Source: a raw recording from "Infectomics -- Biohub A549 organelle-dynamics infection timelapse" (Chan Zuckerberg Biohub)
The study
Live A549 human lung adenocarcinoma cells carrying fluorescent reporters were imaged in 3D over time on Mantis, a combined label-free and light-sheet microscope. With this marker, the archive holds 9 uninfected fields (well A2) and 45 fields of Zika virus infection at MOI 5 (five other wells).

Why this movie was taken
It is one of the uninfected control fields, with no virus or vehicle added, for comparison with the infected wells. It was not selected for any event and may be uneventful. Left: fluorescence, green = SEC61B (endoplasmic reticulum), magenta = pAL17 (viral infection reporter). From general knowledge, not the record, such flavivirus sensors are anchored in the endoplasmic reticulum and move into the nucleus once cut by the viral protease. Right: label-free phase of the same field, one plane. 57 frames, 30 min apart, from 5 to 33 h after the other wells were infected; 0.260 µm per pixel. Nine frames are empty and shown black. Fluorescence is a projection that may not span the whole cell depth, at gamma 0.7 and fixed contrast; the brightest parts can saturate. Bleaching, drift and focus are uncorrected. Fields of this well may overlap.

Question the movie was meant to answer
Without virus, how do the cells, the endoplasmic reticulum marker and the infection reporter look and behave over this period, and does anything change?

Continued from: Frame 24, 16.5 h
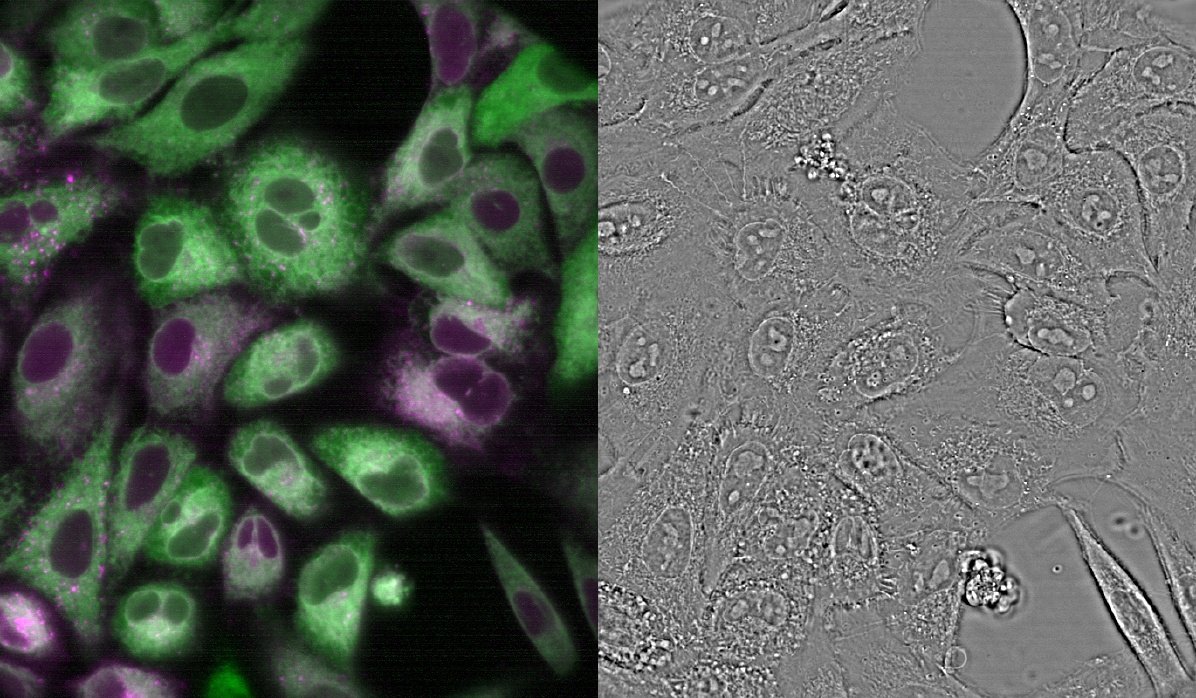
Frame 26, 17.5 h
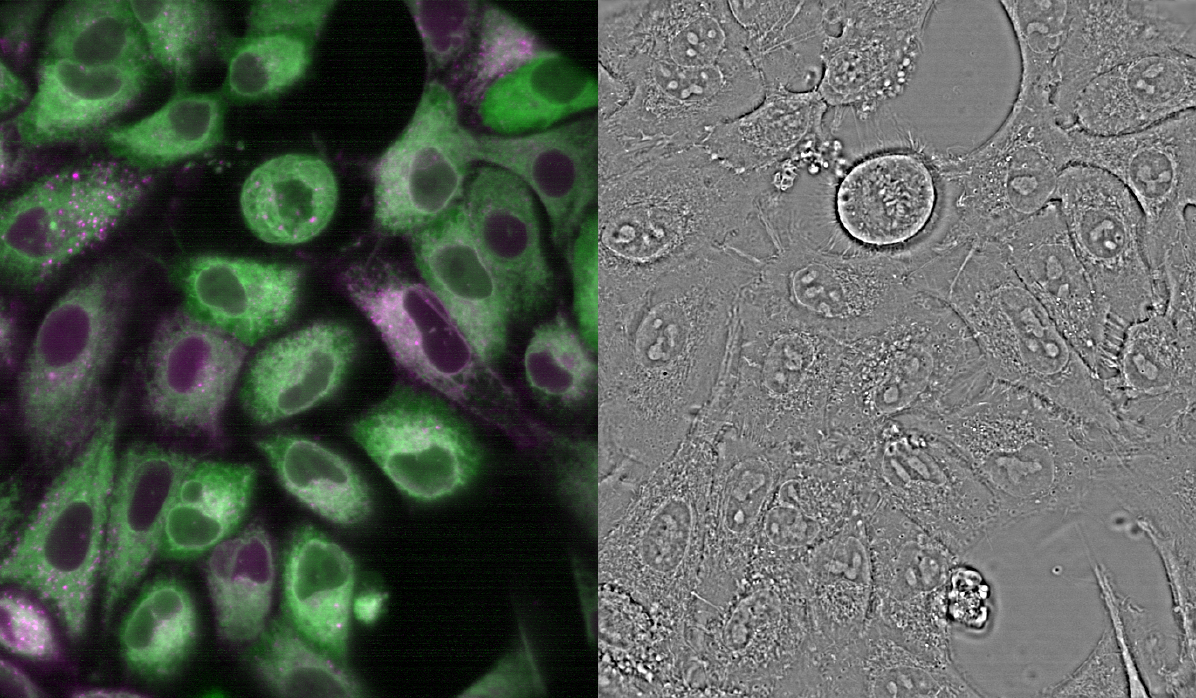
Two more uninfected cells went through or entered mitosis. At the top, a large cell with an intact nuclear rim at 16.5 h had become two joined round daughters by 17.0 h. They separated by 17.5 h with SEC61B-rimmed nuclei, so it passed from interphase appearance to cytokinesis within about 30 min.

Beside it, the cell with two large nuclear compartments and a smaller one shows mitotic entry unusually well. At 17.0 h SEC61B filaments radiate from a point between the compartments, probably ER or envelope drawn toward centrosomes by microtubules, while phase no longer resolves nucleoli. By 17.5 h it is spherical, with one central gap where chromosomes and spindle probably exclude ER. The compartments apparently share one mitosis; whether the spindle is bipolar is unclear.

The pAL17-rich neighbours separate, one elongating, the other leaving retraction fibres. A long SEC61B line reappears across the elongating nucleus, so the fold I called relaxing was probably reoriented or out of plane. Interphase nuclei still carry only about half the pAL17 of their cytoplasm.

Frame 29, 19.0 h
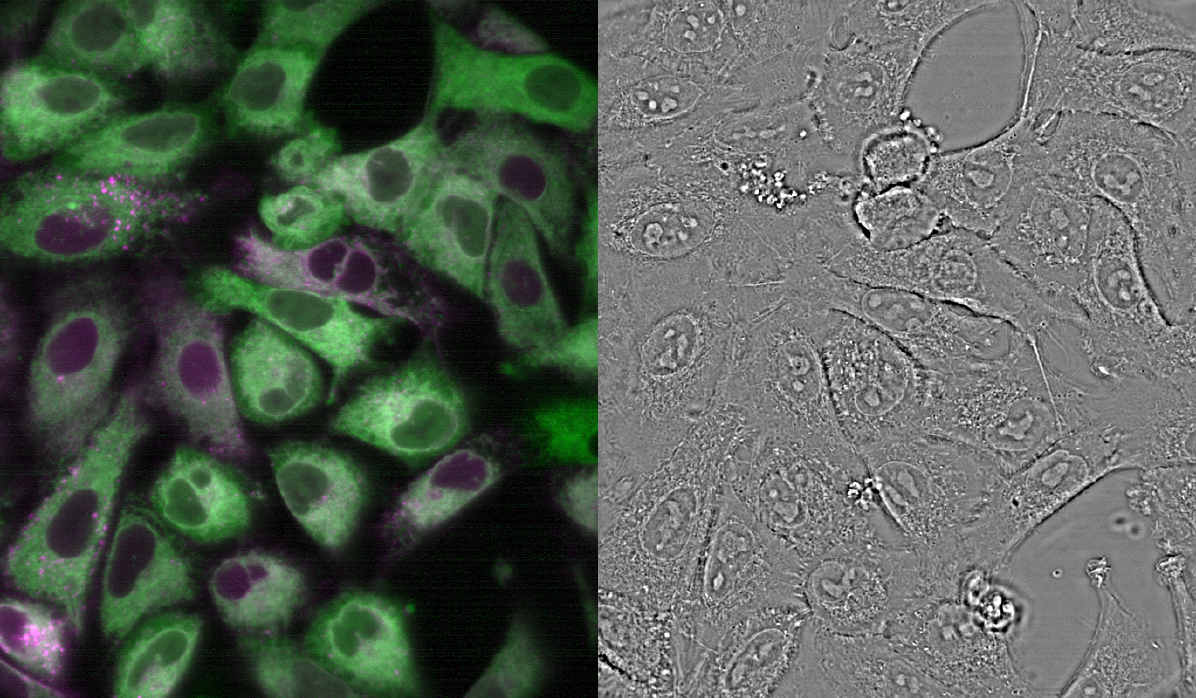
The uninfected cell that carried several nuclear compartments finally divided, after an unusually long mitosis. It stayed round through 18.5 h, with a gap in the ER signal that remained visible, and became two compact bodies by 19.0 h. At least an hour rounded contrasts with the roughly 30 min seen in its neighbour, probably because a spindle checkpoint held it until an abnormal chromosome set attached. The bodies look unequal and the smaller one is blebbing, so uneven partition or early damage is possible, though focus and normal cytokinetic blebbing are alternatives. The previous division's daughters have flattened around rimmed, smoother nuclei.

The folded nucleus of the pAL17-rich cell changed from a long oval with a lengthwise line to two lobes nearly divided by SEC61B-positive membrane. The rim stays closed and the nuclear space stays darker than the ER throughout, so this is interphase reshaping, not mitosis. Its pAL17-rich neighbour crawled into the central gap, extending sparse reticular ER behind and ahead of its nucleus.

The dead cell's beads persist in phase, but their SEC61B has again faded.

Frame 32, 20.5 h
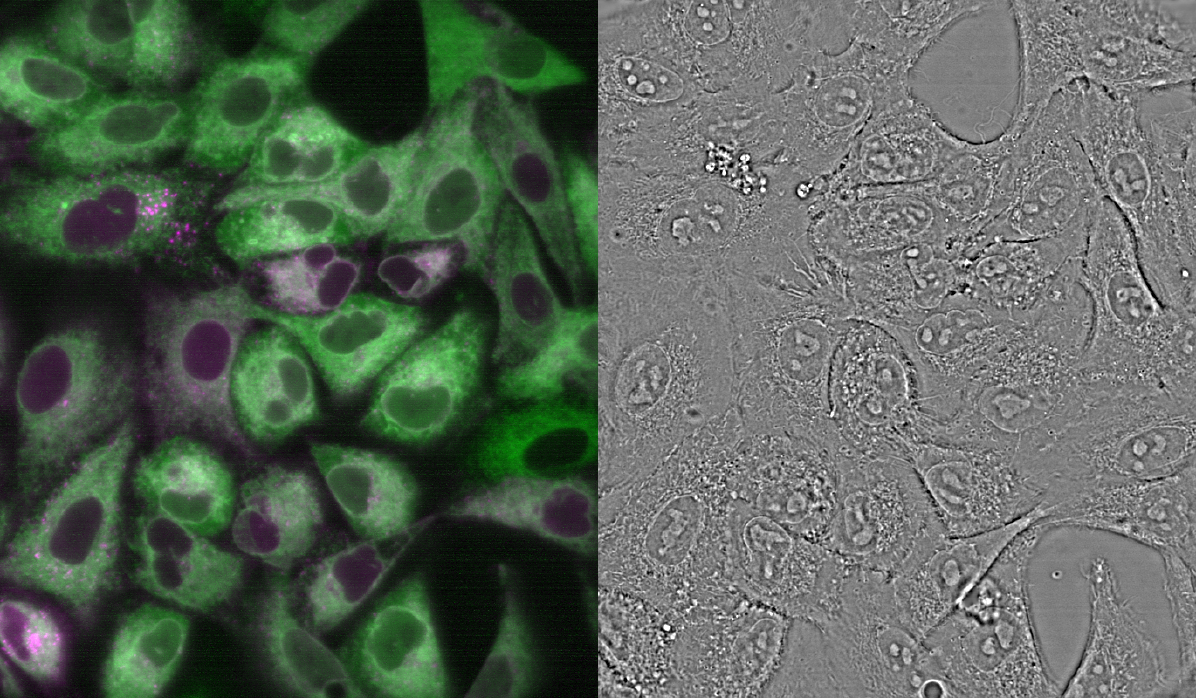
The pAL17-rich cell with the two-lobed nucleus divided without virus, giving the quickest reporter test so far. By 19.5 h it was round, its nuclear rim was gone and both markers were dispersed around dark central patches, probably chromosomes. By 20.0 h two daughters had SEC61B-rimmed, lobed nuclei, and by 20.5 h they were flattening. Their nuclear pAL17 is close to its level before mitosis and clearly below the ER packed beside it. An open mitosis gave the reporter access to the chromosomes, yet the closing envelopes trapped or imported no excess, as expected if most of it is membrane-tethered. I called its lobing only interphase reshaping; since mitosis followed within 30 min, late G2 or prophase deformation may have contributed.

Both products of the delayed mitosis respread by 20.0 h, so the smaller one's blebbing did not lead to visible death. The upper daughter's nucleus appears divided into several compartments while the lower one's is a single oval by 20.5 h, consistent with uneven segregation or persistent lobing.

Elsewhere, a pAL17-rich crawler retreated along the gap, drawing out a thin tail. The punctate left-hand cell's nucleus became notched while its puncta gathered on one side.

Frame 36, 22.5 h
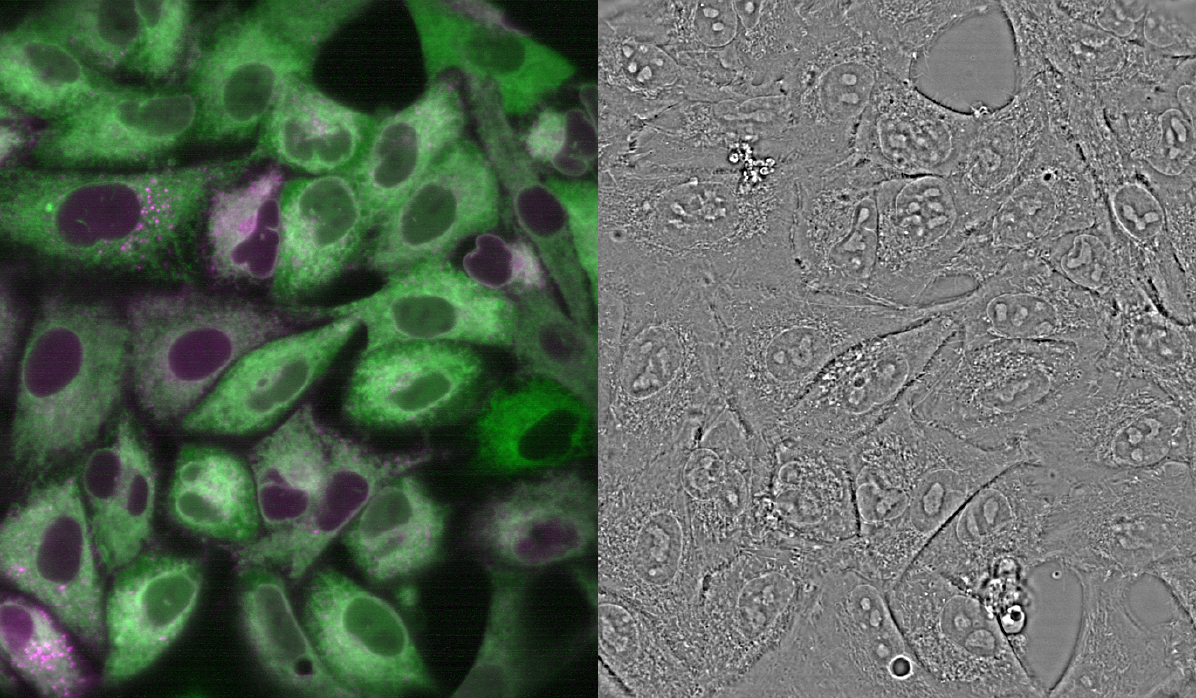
Interphase migration and nuclear reshaping dominate these two hours, with no clear new division. The pAL17-rich sisters born near 20 h crawled apart, and a small gap opened between them by 21.0-21.5 h. Their nuclei remain lobed, SEC61B-rimmed and dimmer in pAL17 than the ER beside them, so the shape outlasts envelope reassembly while the sensor stays out.

In the central SEC61B-rich cell, two seemingly separate nuclear compartments merge by 21.5 h into one bean-shaped outline as the cell changes from domed to spindle-shaped. These were probably lobes of one nucleus that came into view as it turned or flattened. The reverse occurs lower left, where a narrowing cell's broad nucleus appears as two ovals by 22.0 h, with no mitotic rounding; squeezing by neighbours could contribute. The upper product of the delayed mitosis keeps a deeply notched nucleus, its sister a smoother one.

The punctate cell's nucleus lost its notch, retaining short SEC61B lines, probably infoldings. At lower right, a weakly labelled cell extended a narrow arm that met the cells across the bare gap by 21.5 h, splitting and partly closing it.

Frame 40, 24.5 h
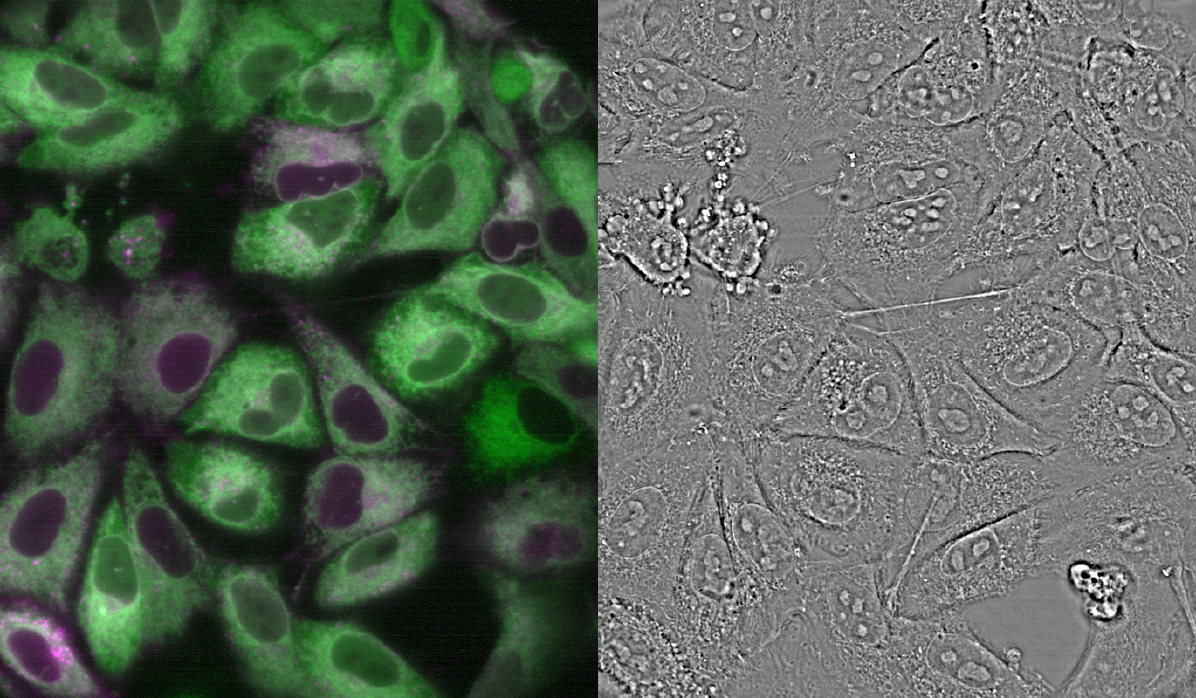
Two more uninfected cells divided, one of them the long-lived punctate cell at the left. Its nucleus was intact at 23.5 h. By 24.0 h the rim was gone, SEC61B had gathered into coarse patches, the pAL17 puncta were scattered around a dark central area, and phase showed a radial array there, probably prometaphase chromosomes. By 24.5 h two small, heavily blebbing bodies remained in the vacated space. They are probably daughters; blebbing is common at cytokinesis, but its extent here also allows early death, so their respreading will be the test.

At the upper right, the SEC61B-rich cell beside the bare gap was still stretched at 23.5 h and had become two round daughters by 24.0 h. The gap closed by 24.5 h as cells moved in.

The lower-left nucleus that appeared as two ovals became one oval by 23.0 h without rounding, supporting a lobed single nucleus. The central bean-shaped nucleus became two-lobed again. In the lower centre, two pAL17-rich neighbours separated, one crawling upward. Across the field, nuclei still carry about half the pAL17 of their cytoplasm.

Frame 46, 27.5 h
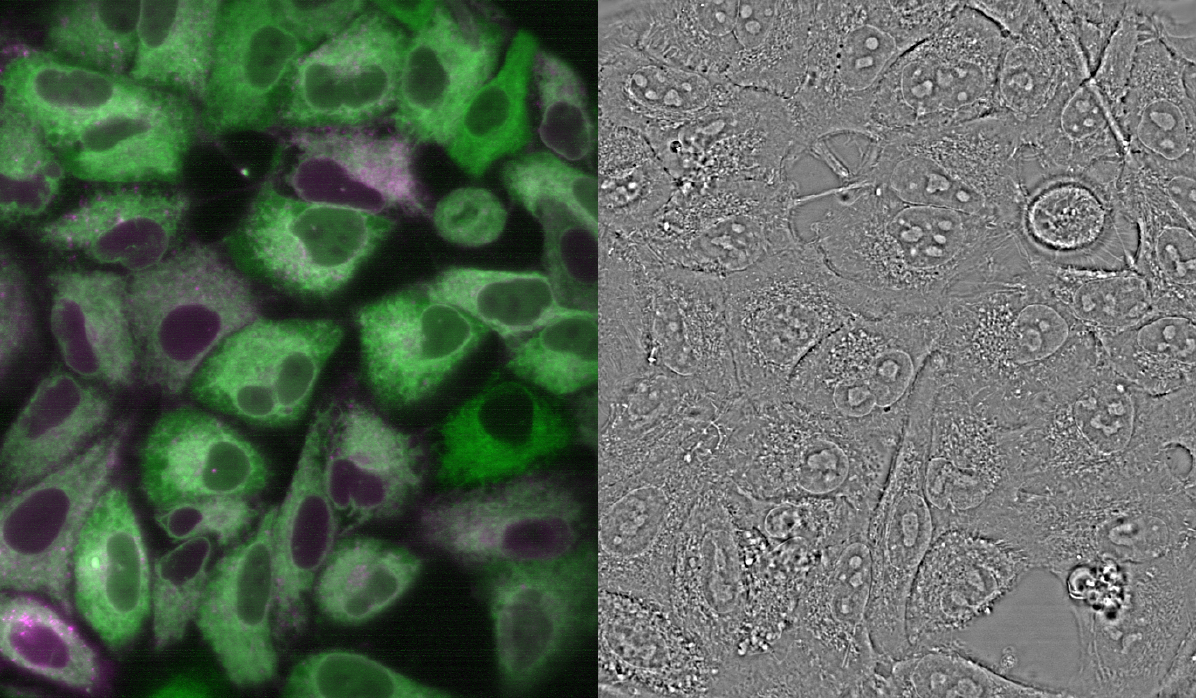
Division continues in this uninfected field, and the blebbing daughters of the punctate cell survived. By 25.0 h both had respread, and the one farther from the edge already had a lobed, SEC61B-rimmed nucleus with puncta clustered beside it. Their blebbing was therefore cytokinetic, probably transient actomyosin contraction, not early death.

Two more pAL17-rich cells divided. The large left-hand cell lost its nuclear outline by 25.0 h, contracted onto retraction fibres at 25.5 h and became two cells with separate nuclei by 26.0 h. The narrow lower-left cell rounded without a visible nucleus at 26.0 h and was a pair at 26.5 h; by 27.5 h its daughters had small, rimmed nuclei. These stay well below their cytoplasm in pAL17, so two more open mitoses ended without nuclear build-up of the sensor. At the upper right, a SEC61B-rich cell was flat at 27.0 h but spherical at 27.5 h, with gaps in its ER, probably prometaphase or metaphase.

The tapered central cell crawled against its neighbour, whose nucleus became indented by 26.0 h, probably by compression. The SEC61B-rich central cell stayed two-lobed throughout, so two touching nuclei again seem possible.

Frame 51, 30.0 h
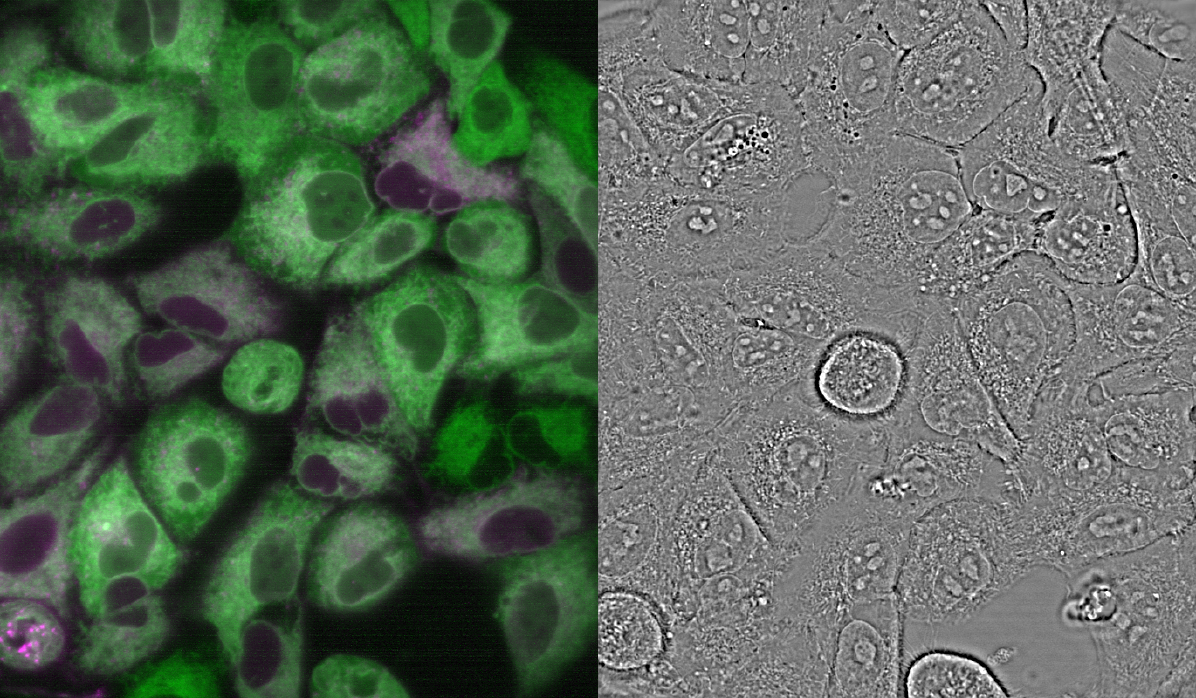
Mitosis dominates this interval in the uninfected field. The upper-right spherical cell had become two angular daughters by 28.0 h, confirming mitosis. A central-left cell with a round, rimmed nucleus at 28.0 h had contracted onto retraction fibres by 28.5 h, its reporter dispersed around a dark patch, probably chromosomes. By 29.0 h it was two daughters whose nuclei hold about half the pAL17 of nearby cytoplasm, close to the level before division, so none was gained. At the right, a SEC61B-bright cell with little pAL17 showed two parallel chromosome-like bands at 29.0 h, probably anaphase, and two daughters by 29.5 h.

The central two-lobed cell was spherical with gaps in its ER by 30.0 h, so both compartments probably entered one mitosis. One compartment faded by 29.0-29.5 h while the other stayed distinct. Staggered envelope breakdown would favour separate nuclei, but a focus shift is possible.

A cell at the bottom edge, flat at 29.5 h, was also round by 30.0 h. The lower-left pAL17-bright cell rounded too, its reporter gathered in coarse clumps. Mitosis is likely, but toxicity from overexpression remains possible; division or respreading would distinguish them.

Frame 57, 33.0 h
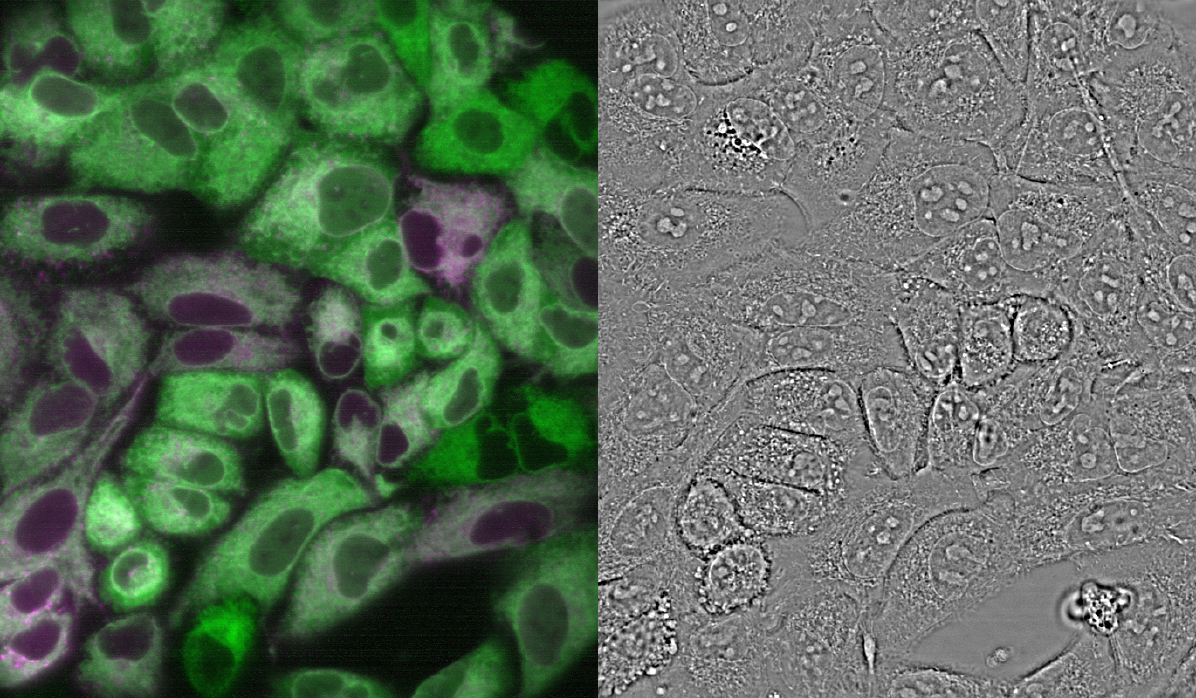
Mitosis sweeps through this uninfected field. The central spherical cell split by 30.5 h into unequal daughters, so its two-compartment nucleus caused no long mitotic delay. The larger daughter keeps a folded, SEC61B-partitioned nucleus, so the irregularity may be passed on. The neighbour with a large and a small nuclear compartment was flat at 31.0 h, rounded without a rim at 31.5 h and two cells by 32.0 h. Two more SEC61B-rich cells rounded, then divided by 32.5 h. The round bottom-edge cell was two by 31.0 h. An upper-left cell rounded at 31.0 h was two by 31.5 h, and a right-hand cell flat at 31.0 h was a blebbing pair at 31.5 h, respread with rimmed nuclei by 32.0 h.

The lower-left clumped pAL17 cell became two cells with rimmed nuclei by 31.0 h, so its rounding was mitotic rather than a sign of lethal reporter toxicity; the puncta persist. A central pAL17-rich cell dispersed both markers at 32.0 h and divided by 32.5 h; by 33.0 h its daughters' nuclei hold less than half the pAL17 of nearby cytoplasm, as before.

The control therefore ends crowded and proliferating, with faint diffuse pAL17 in nuclei but no nucleus seen concentrating it. That is the baseline for infected wells.

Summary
This uninfected A549 population grew from loose islands at 5.0 h into a nearly continuous sheet by 33.0 h, as cells crawled into bare substrate and divided repeatedly; the clearly labelled area roughly doubled, from about 40% to 80% of the field. In interphase, SEC61B marks a reticulum dense around the nucleus and continuous with the nuclear rim. At mitosis the rim disappears and gaps open in the ER, probably where chromosomes and spindle exclude it; daughters regain a rim within about 30-60 min. Most divisions passed from interphase appearance to two daughters in 30-60 min, such as 16.5-17.0 h at the top, but one multi-compartment cell stayed round from 17.5 to 18.5 h and was two by 19.0 h. Divisions recurred throughout, with at least eight completed between 30.0 and 32.5 h. pAL17 follows the ER and puncta. Its faint nuclear signal dispersed at mitosis and returned to about its former level, without accumulating (19.5-20.5 and 32.0-33.0 h). One cell fragmented by 6.0 h; its remains persisted beside living neighbours.

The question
The movie answers this clearly. Without virus, cells stay attached, motile and proliferating, and density rises markedly (compare 5.0, 16.5 and 33.0 h). SEC61B keeps its perinuclear reticulum and nuclear rim in interphase, with reversible reorganisation at mitosis. pAL17 does not switch to the nucleus: measured nuclei hold about 0.6 of the surrounding cytoplasmic level early and 0.5 late, almost never exceeding it, and a second field of this well agrees, though it may show the same cells. In one infected field measured the same way, the typical ratio was 0.7-0.8 until 8.5 h and above 2 from 17.5 h, from few nuclei. Faint nuclear pAL17 alone therefore cannot identify infection, but a nucleus clearly brighter than its cytoplasm can. Typical pAL17 brightness fell by roughly 45% over the movie in both uninfected fields, from bleaching, dilution by growth or focus, so ratios are safer than raw intensity. One well cannot give background rates.

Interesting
First, repeated open mitoses leave no excess pAL17 in daughter nuclei (11.0-13.5, 19.5-20.5 h). In a similar sensor the released part carries a nuclear import signal [PMC9640912]; if pAL17 does too, little of it is free. I am confident that it does not accumulate, less so about why. The residual signal could be out-of-focus ER or a small untethered fraction. Nuclei that look pAL17-rich differ mainly in SEC61B (about 0.2 of cytoplasm, against 0.4 in other nuclei). A cleavage-dead sensor, immunoblotting and nuclear photobleaching would separate these.

Second, cells with several apparent nuclear compartments still divide, one after a long mitosis (17.5-19.0 h), another promptly but unequally (30.0-30.5 h). Chromosome missegregation is possible; confidence is low to moderate, since lobed nuclei look similar. Live histone and tubulin markers with complete z-stacks would show spindle polarity and lagging chromosomes.

Third, SEC61B lines cross some nuclei and change during migration (15.5-17.5 h), suggesting envelope infoldings reshaped by cytoskeletal force. The lines are clear; the cause is a guess. Lamin and outer-membrane labelling, higher axial resolution and acute actomyosin or microtubule inhibition would test it.

